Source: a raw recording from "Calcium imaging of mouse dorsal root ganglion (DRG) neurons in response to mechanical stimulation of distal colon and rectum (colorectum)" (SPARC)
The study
Colorectum, spinal nerves and attached T12 to S1 DRGs were kept ex vivo in 32–34°C Krebs solution. The authors stimulated the colorectum mechanically, then chemically, to characterise its sensory neurons and map them across ganglia.

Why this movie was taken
It is one of many routine recordings, not chosen for its content. It shows a T13 DRG from a female mouse (29.9 weeks, saline group). VGLUT2 sensory neurons express GCaMP6f (brighter when calcium rises); only a small share of a ganglion's neurons serve the colon. The file name suggests graded colorectal distension (15 to 60 mmHg steps); this is probable, not certain, and onset times are not recorded. Top: widefield fluorescence, reduced in size. Bottom: same field, aligned, each spot's rise over baseline relative to its surroundings (black none, white 4%), lightly smoothed, one contrast throughout. It hides field-wide changes; focus shifts, movement or debris can light it up, and rings or crescents during shifts are probably dust. One frame in 12 of 2100 was kept (175), so brief events can be missed. No time stamps; complete recordings in this series last about 30–35 s. Scale unknown.

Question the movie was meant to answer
Do any neurons in this ganglion change calcium during the recording, and if so which, when and for how long?

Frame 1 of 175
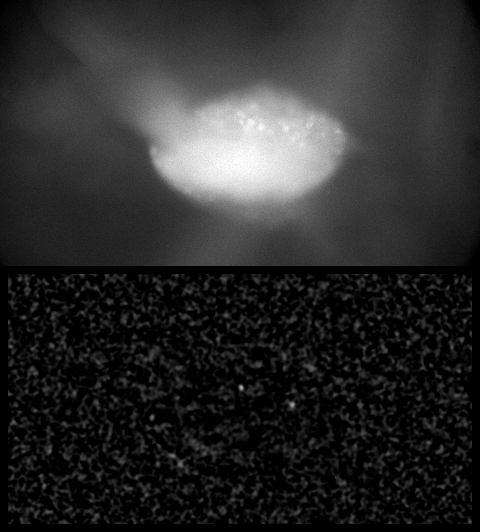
This T13 ganglion holds the cell bodies of sensory neurons, each joined by a branching axon to a peripheral target and to the spinal cord. Colonic afferents at this level are known to run mainly in the splanchnic nerves. Stretch of the gut wall opens mechanosensitive channels in their endings, and the resulting spikes travel toward the cord and can invade the soma. There, voltage-gated channels admit calcium, which GCaMP6f reports with a fast rise and slower decay. Distension, if that is the stimulus here, would test which few somata serve the colon and whether they fire briefly or throughout the stretch.

At the start, the ganglion appears largely quiet. Its oval body glows between fainter nerve or root trunks, and individual somata are resolved mainly in one cluster on one side; elsewhere, out-of-focus neurons probably merge into haze. Steady brightness among those somata may reflect reporter level, depth or resting calcium, so it is not evidence of firing. The change map shows two weak, soma-sized spots within the resolved cluster, possibly slightly raised calcium or ongoing activity. Fainter spots along the ganglion's margin more likely reflect slight movement. One frame cannot separate these, so no response can yet be assigned.

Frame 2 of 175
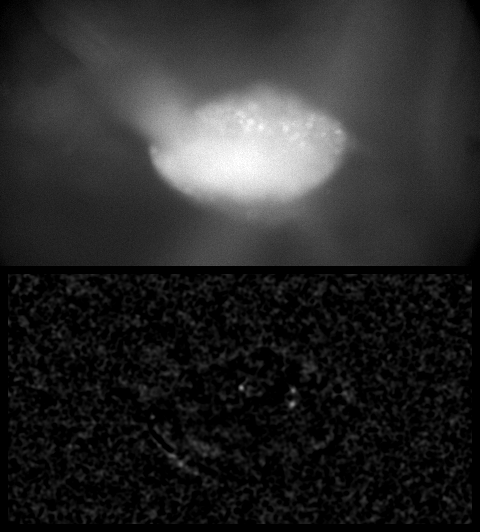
No neuron in the ganglion yet shows a convincing calcium response, and the clearest change is probably a slight shift of the whole organ. Along one edge, the faint marginal spots have joined into a thin bright line beside a dark one, as happens when a bright tissue border moves a little against its baseline position. This supports the earlier reading of movement there rather than firing.

The two weak soma-sized spots in the resolved cluster persist at much the same strength. If they are neurons, their calcium was already slightly raised when the recording began. GCaMP6f decays over hundreds of milliseconds, so persistence across this interval, probably about 0.2 s, cannot separate ongoing spiking from a fading earlier transient. A third weak spot now appears beside one of them. It could be a neighbouring soma starting to admit calcium, but because it arises with the edge shift, a bright cell slightly displaced is equally plausible.

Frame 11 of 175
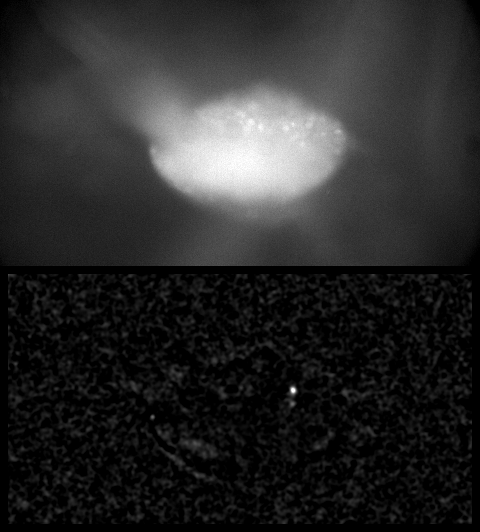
One neuron in the resolved cluster is now loading with calcium, the first convincing response in this ganglion. The weak third spot from the last note climbs at a fixed position to about the top of the map's 4% range, over probably 1.5 to 2 s, while the edge line hardly strengthens. Movement is therefore no longer an equally good explanation. A single spike would give GCaMP6f a quick rise followed by decay, so this sustained climb suggests repeated spikes, each admitting calcium before the last load is cleared. Colonic stretch could drive such a train, but spontaneous firing is possible without a known onset.

The two spots present from the start behave differently: one fades almost completely and the one beside the active soma dims. They may be somata clearing an earlier calcium load, though small shifts, or the bright neighbour raising the local reference, could contribute. The rest of the resolved cluster shows no comparable rise, so any recruitment is so far highly selective.

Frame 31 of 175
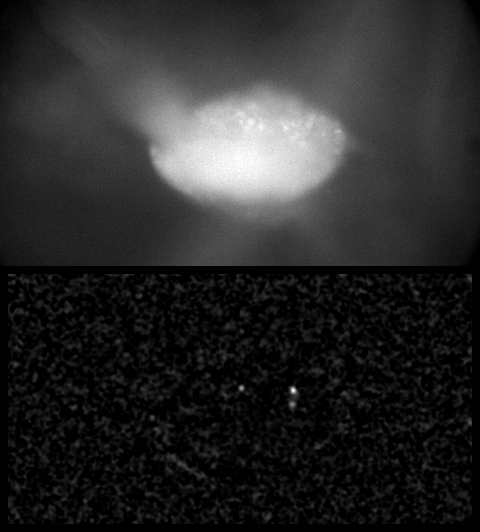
A second neuron is loading calcium again while the first stays loaded, so activity in this ganglion now spans two separated somata. The first has held most of its rise for probably 3.5 to 4 s, far longer than GCaMP6f would glow after a single spike. Its axon is therefore probably still delivering spikes, though slow calcium clearance could prolong the signal. That would suit a slowly adapting stretch afferent, but nothing here identifies its target.

The second response arises in the same soma that was raised at the start and then faded. That cell empties fully, stays at baseline for probably 2 to 2.5 s, and then climbs clearly over about 0.7 to 1 s. The edge line does not strengthen in step, so movement is an unlikely cause. Because the cell was raised before, this is probably renewed firing and not the first recruitment of a high-threshold afferent.

A much fainter soma-sized spot toward the ganglion's margin emerges slightly earlier and lingers, still provisional. The weak companion beside the first soma persists and is slightly stronger at the end, which weakens my earlier suggestion that it was simply clearing old calcium. It may be a weakly active neighbour, or partly light spread from the first cell.

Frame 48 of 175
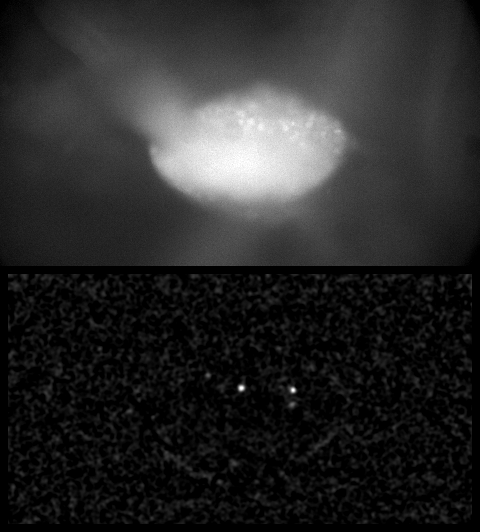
The second neuron now carries a strong, sustained calcium load. It needs probably 2.2 to 2.6 s in all to climb from baseline to about the top of the map's range, then holds there for roughly 1.5 to 2 s. As in the first cell, a climb and plateau suggest a spike train rather than a single spike, with calcium entry roughly balancing clearance, although clipping at 4% could hide further change.

The first neuron stays raised but dips midway and then recovers much of its signal. Silent neighbouring somata change less than this, so it may have slowed its firing briefly, although the edge line strengthens slightly at the dip and a small shift could contribute. Its weak companion persists.

The faint soma-sized spot beyond the second neuron, toward the ganglion's margin, strengthens to a peak and then weakens. Its rise is several times the changes in silent neighbours, so it is probably a weakly firing or deeper neuron, not displacement. It rises and peaks close to the second neuron's own climb, as a shared drive might produce, but two cells overlapping once could be chance, and nothing here shows the stimulus.

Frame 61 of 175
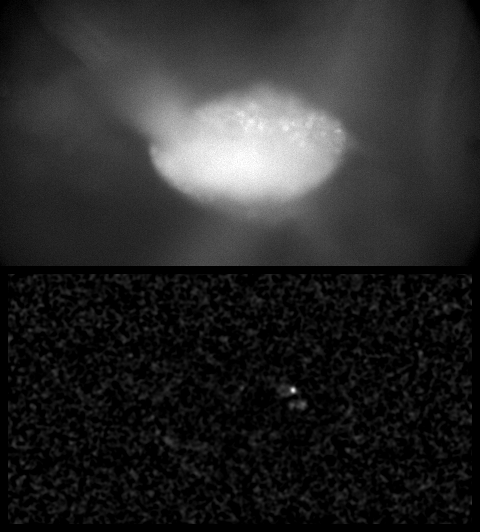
The second neuron is ending its response and has cleared most of its calcium, while the first remains strongly loaded. Its signal holds near the top of the range, then dims almost to the noise within about 1.5 to 2 s, ending an episode of probably 6 to 7 s. The first soma barely changes, so a general focus shift is unlikely. Spiking probably ceased or tapered as pumps and mitochondria removed calcium; the fall may thus outlast the last spike. If stretch is maintained, this could be adaptation, whereas the first cell would be adapting more slowly; a spontaneous burst ending is equally possible.

The faint marginal soma fades over the same part of the interval, slightly ahead of the second neuron, so the two weaken as well as rise at similar times.

Near the first soma, the long-standing weak companion dims gradually and is joined late by a similar adjacent spot as the edge line weakens, which argues against movement. This could be another weakly active neighbour. A broader haze on the soma's other side could be a deeper neuron or scattered light.

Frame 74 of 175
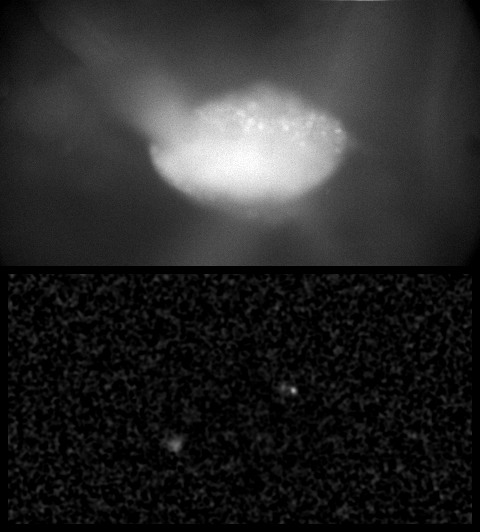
Another, probably deeper neuron begins loading calcium in the hazy part of the ganglion, well away from the first two. Its broad, soft-edged spot is faint at first, strengthens over probably 1 to 1.5 s, then holds for several tenths of a second. Scatter from an out-of-focus soma would give this shape and could dilute the apparent rise, so its modest brightness need not mean weak firing. The spot lies near the margin, where a faint edge streak appeared earlier, but it grows as a compact patch while edge signals stay weak, so calcium entry is likelier than movement.

The first neuron stays active but dims late, perhaps as its firing slows. The diffuse signal beside it persists, consistent with a deeper neighbour.

The two companion spots part ways. The recent one is largely gone within about 1 s, with one faint return, whereas the older one dims gradually through the whole interval. A brief, weak response in one neighbour and a slow calcium decline in the other would explain this, although small shifts could contribute. Any distension link remains unproven.

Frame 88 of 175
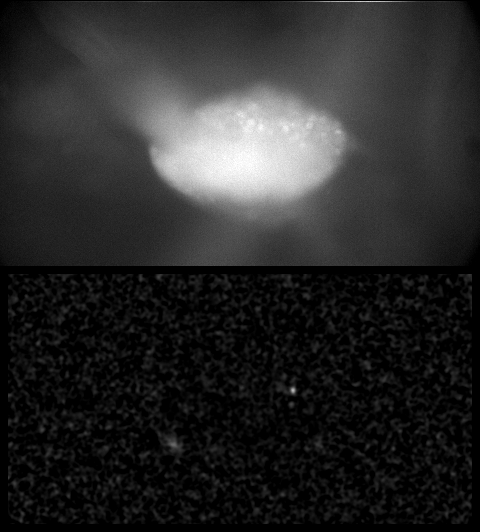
The deeper neuron keeps its calcium raised throughout this interval. Its soft patch stays in place for probably 2 to 2.5 s, with two peaks separated by a partial dip, and is weaker and more spread out at the end, while the ganglion's edge stays quiet. Firing has probably lasted longer than a single spike and may be slowing, so that clearance outpaces entry. The late spreading could be scatter or a neighbouring deep soma.

The first neuron dims further for about 1 s, then regains part of its signal, so its response has not ended. A slowing and resumption of spiking would explain this, but the ganglion moves slightly back and forth over the same second or so, and silent neighbouring somata vary by about as much in brightness. The swing is therefore weak evidence for a change in firing. The diffuse signal beside the soma weakens meanwhile.

A companion spot flickers weakly beside the first soma, still too faint to separate activity from displacement. The second neuron stays near baseline apart from a faint rise of about 1 s near the end, during the same small displacement, so no new episode can be claimed.

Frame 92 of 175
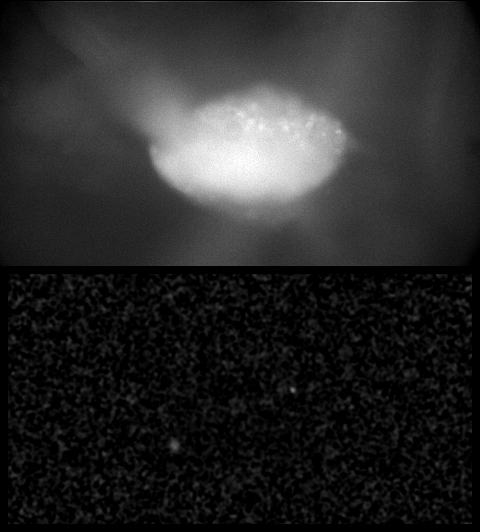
The first neuron is losing calcium again, and its signal now stands only modestly above the map's noise. It dims over probably 0.7 to 0.8 s without moving, while the ganglion's edge stays quiet, so slower or paused spiking with continued calcium clearance is the likeliest cause. Because this cell has recovered from an earlier dip, its episode may not be over. Its small companion fades at the same time, which would fit light spread from the soma, although separate weak activity is still possible.

The deeper neuron stays raised, only slightly weaker than before. Its patch loses the diffuse wing on one side and tightens into a compact, soma-like spot. The wing may have been a neighbouring deep cell that has since quietened, or an effect of slightly changed focus. The first neuron loses over a third of its signal while the deeper one loses much less, which suggests independent firing but does not exclude a small focus change. The second neuron is quiet again.

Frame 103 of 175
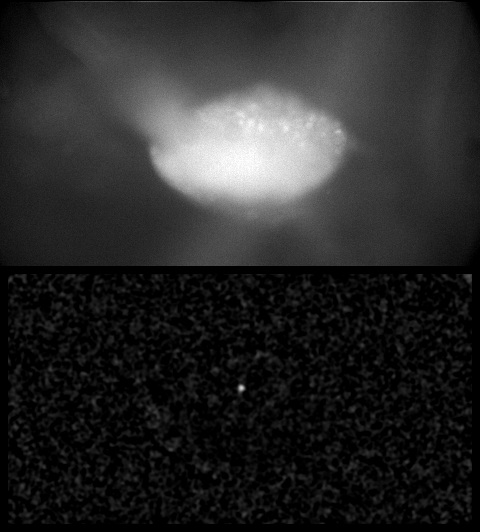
The second neuron begins loading calcium again just as the first falls silent. Its compact spot is absent or barely detectable, then climbs steadily over probably 1 to 1.2 s to well up the map's range. It lies exactly where the earlier episode did, so this is the same soma firing anew after a pause of probably 6 to 7 s, and not a fresh recruit. The sustained climb again suggests repeated spikes.

The first neuron sinks into the noise within about 0.7 s and does not recover, so its long episode, probably 16 to 18 s, has at least paused.

The deeper neuron holds its calcium for most of the interval, then fades to a faint remnant within about 0.4 to 0.6 s. Spiking may have stopped, letting pumps clear the load. However, faint arcs and a diffuse patch appear nearby at the same moment, so a small shift or focus change could exaggerate this abrupt loss. The second neuron's continued rise argues against a shift explaining its own signal.

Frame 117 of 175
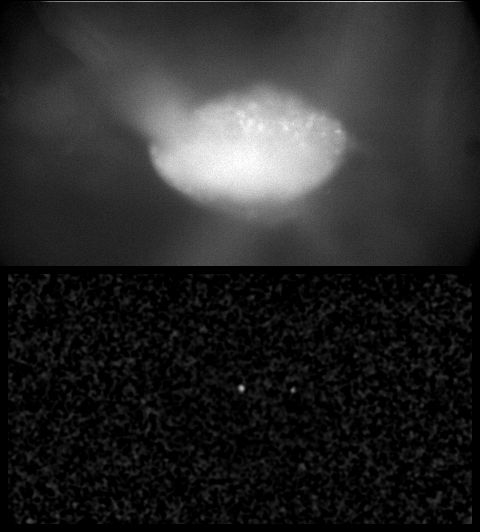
The first neuron begins loading calcium again while the second stays active. After a silence of probably 2.5 to 3 s its compact spot returns at exactly its earlier position, emerges within about 0.4 s, and then persists and strengthens slightly for roughly 0.9 s. No bright edge line appears along the ganglion and silent neighbouring somata do not brighten, so calcium entry is likelier than movement. A signal still growing after this long suggests several spikes rather than one. It is about a third of the cell's earlier peak, consistent with a lower firing rate.

The second neuron holds its load for about 2.5 s, sagging from an early peak and picking up again at the end. Probably its firing has eased and then quickened, with calcium entry nearly matching clearance.

The deeper neuron does not clearly recover. Faint, changing arcs near it look more like displacement than firing. No new soma has convincingly joined, so activity is recurring in the two cells that responded before. A shared drive could restart both, but they resume about 2 s apart, and whether a stimulus is involved remains unknown.

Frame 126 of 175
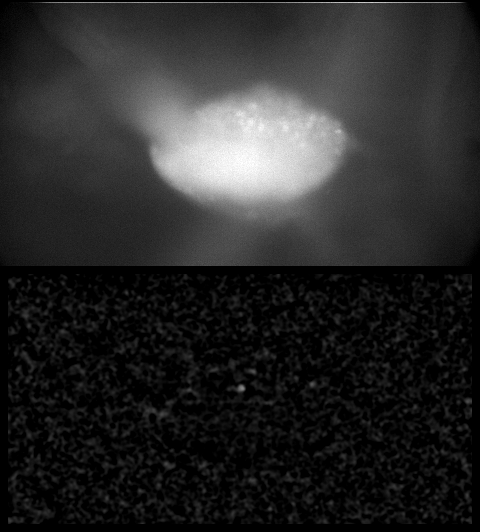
The second neuron keeps its calcium raised while the first falls silent again. The second brightens by about a third over roughly half a second, then loses some two fifths of that signal over the next second or so, yet remains the strongest signal in the ganglion. Its episode has now lasted roughly 5 to 6 s, so spikes probably still arrive, in an early surge and then more slowly.

The first neuron wavers at a modest level for most of a second, then drops into the noise within about 0.6 to 0.8 s. Its second episode has therefore lasted only probably 2.5 to 3 s and stayed far weaker than its first. A short, lower-rate burst followed by clearance is the likeliest cause.

Faint arcs strengthen around the deeper neuron's region as this happens, indicating a small shift. It may exaggerate both late falls, though silent neighbouring somata change little. Weak spots arising alongside the arcs in the resolved cluster could be displaced bright cells, so I count no new recruitment.

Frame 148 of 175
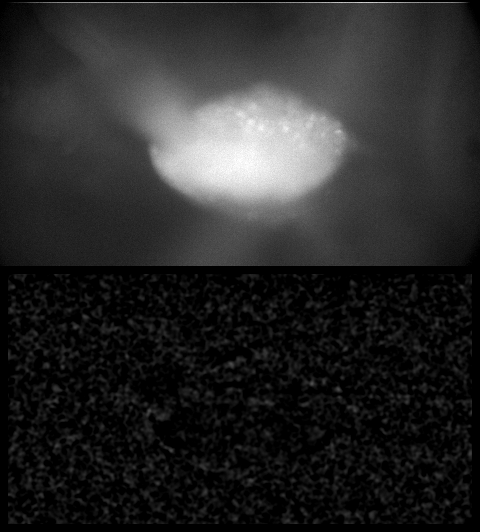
The second neuron ends its episode, leaving no soma in this ganglion with a convincing calcium signal. It dips, recovers over about half a second to stay compact and bright, then loses about half its signal within probably 0.7 to 0.8 s. A faint streak lingers for another second or more before it sinks into the noise. The recovery suggests one more group of spikes, after which firing stopped or tapered and clearance emptied the soma. Counting from its onset, this second response lasted probably 7 to 10 s, depending on where the fading tail is cut, and so at least as long as the cell's earlier episode.

The ganglion's edge lines sharpen as the cell fades, so a small shift may have hastened the apparent loss. The signal does not return as those lines weaken, however, which favours a real end to firing. Near the first soma, the spot that briefly joined its companion earlier brightens again for about a second, but during the same shift, so it stays provisional. Other weak spots in the resolved cluster flicker without building, so I count no new recruitment. This quiet could follow the end of a stimulus, adaptation or chance; without stimulus timing, these cannot be separated.

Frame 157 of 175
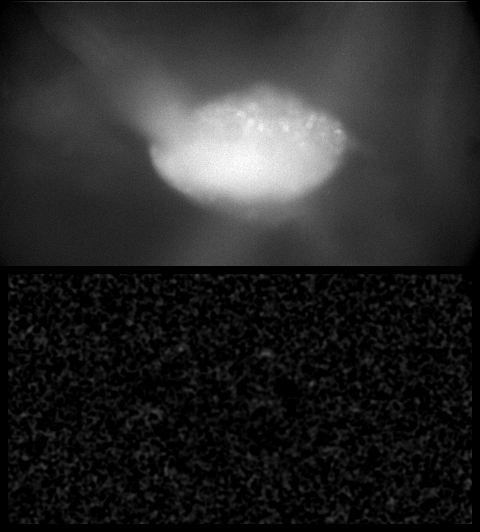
The ganglion stays largely quiet, with no soma in the resolved cluster starting a convincing new calcium response. The second neuron does not reload over probably 1.5 to 1.8 s, even though the ganglion's edge lines fade early in this period. That strengthens the view that its firing really stopped, rather than being hidden by a shift. Calcium clearance has apparently returned the earlier responders close to baseline, although slow firing that raises calcium by less than the map's noise would go undetected.

Late in the interval, a faint spot at the ganglion's upper border is slightly stronger. A superficial neuron beginning to admit calcium would look like this, but weak streaks have flickered along the same border since the recent shift, so slight displacement is likelier. A faint spot within the resolved cluster also remains without building, so neither counts as recruitment.

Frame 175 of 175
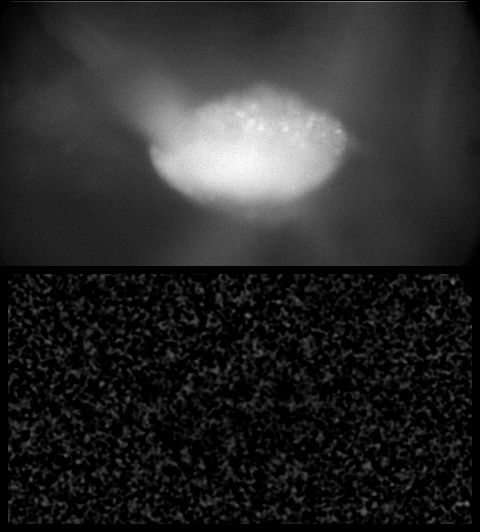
The ganglion ends the recording quiet, with none of the earlier responders reloading calcium over the last 3 to 3.5 s or so. The faint spot at the upper border fades within about a second, returns only as a weak streak, and is gone by the end, so it was probably displacement rather than a superficial neuron starting to fire. Weak spots in the resolved cluster also come and go without building. The grain that strengthens in the final frame covers tissue-free areas too, so it is noise, not widespread activity.

This silence has now outlasted GCaMP6f's decay, which supports a real stop in firing, although slow spiking below the noise could persist. Over the whole recording, two neurons gave strong responses and each fired more than once: the first for probably 16 to 18 s and then briefly again, the second early on and then in two long episodes. A few weaker somata joined for shorter periods. Such sparse, recurring activity could reflect colonic afferents with different adaptation, or gut contractions, but spontaneous firing fits equally well without stimulus timing.

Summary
DRG somata admit calcium when spikes invade them, and GCaMP6f reports that load. Times assume about 0.17–0.2 s per kept frame. Two resolved somata dominate, and both respond more than once. The first neuron is rising from the first frames, nears the map's ceiling by frame 11, declines slowly and unevenly, and is silent by about frame 96 (16–18 s). It returns, at about a third of its peak, from frames 110 to 125 (2.5–3 s). The second is already raised at frame 1, empties by about frame 14, is active from 26 to 62 (6–7 s), and again from 97 until between 137 and 147 (7–10 s).

Weaker signals accompany them: a soma toward the margin (about frames 23–57), a companion beside the first neuron (raised from the start, fading by about 90), and a diffuse patch, possibly a deep neuron (about 65–105). The ganglion then stays quiet to the end. Sustained loads suggest spike trains balanced by clearance.

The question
Yes, a few neurons change calcium, but the movie answers the question only partly. Two are convincing. The spots seen at frames 1, 31, 48 and 126 belong to one cell, the second neuron, and the soma that rises near frame 117 is the first neuron again. Their changes far exceed those of silent neighbouring somata and the signals in two other recordings of this ganglion. The marginal soma, the companion and the diffuse patch are probable; a second spot beside the companion, near frames 62 and 144, is tentative because of slight shifts. Durations are approximate, and neither the stimulus nor the cells' colonic target is shown.

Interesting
1. The second neuron gives two long episodes, 6–7 s apart, plus an earlier one already under way at the start. It could follow repeated stretch or colonic contractions, or be intrinsically bursting. An earlier study of lumbosacral DRGs used 5 s pressure steps (PMC6513768); if that protocol applied here, both episodes outlast a step and the pause does not fit simple following of rising pressure. I am confident of the repeat, but not its cause. Recording pressure simultaneously, then cutting the nerve or blocking contractions, would separate these.

2. The first neuron stays loaded through the second's first episode and pause, then restarts about 2 s after the second does. Slower adaptation or slower clearance could explain the long load. However, its second episode clears within about a second, so slow clearance alone is unlikely. Whether the later overlap reflects shared drive is unknown. Controlled distension with single-unit recording, and clearance measured after brief electrical trains, would test this.

3. The weak companion is raised before the first neuron's signal climbs, stays nearly steady for about 8 s, fades, and does not return with that neuron's weaker second episode. It is thus probably a separately active neighbour. Coupling through satellite glia remains possible: it was absent in 3-month-old mice but present from 8 months (PMC9916822), and this mouse is about 7. The companion's failure to follow the second episode argues against strong coupling. Confocal imaging would test whether it is a separate cell, and stimulating the first neuron with and without a gap-junction blocker would test coupling.

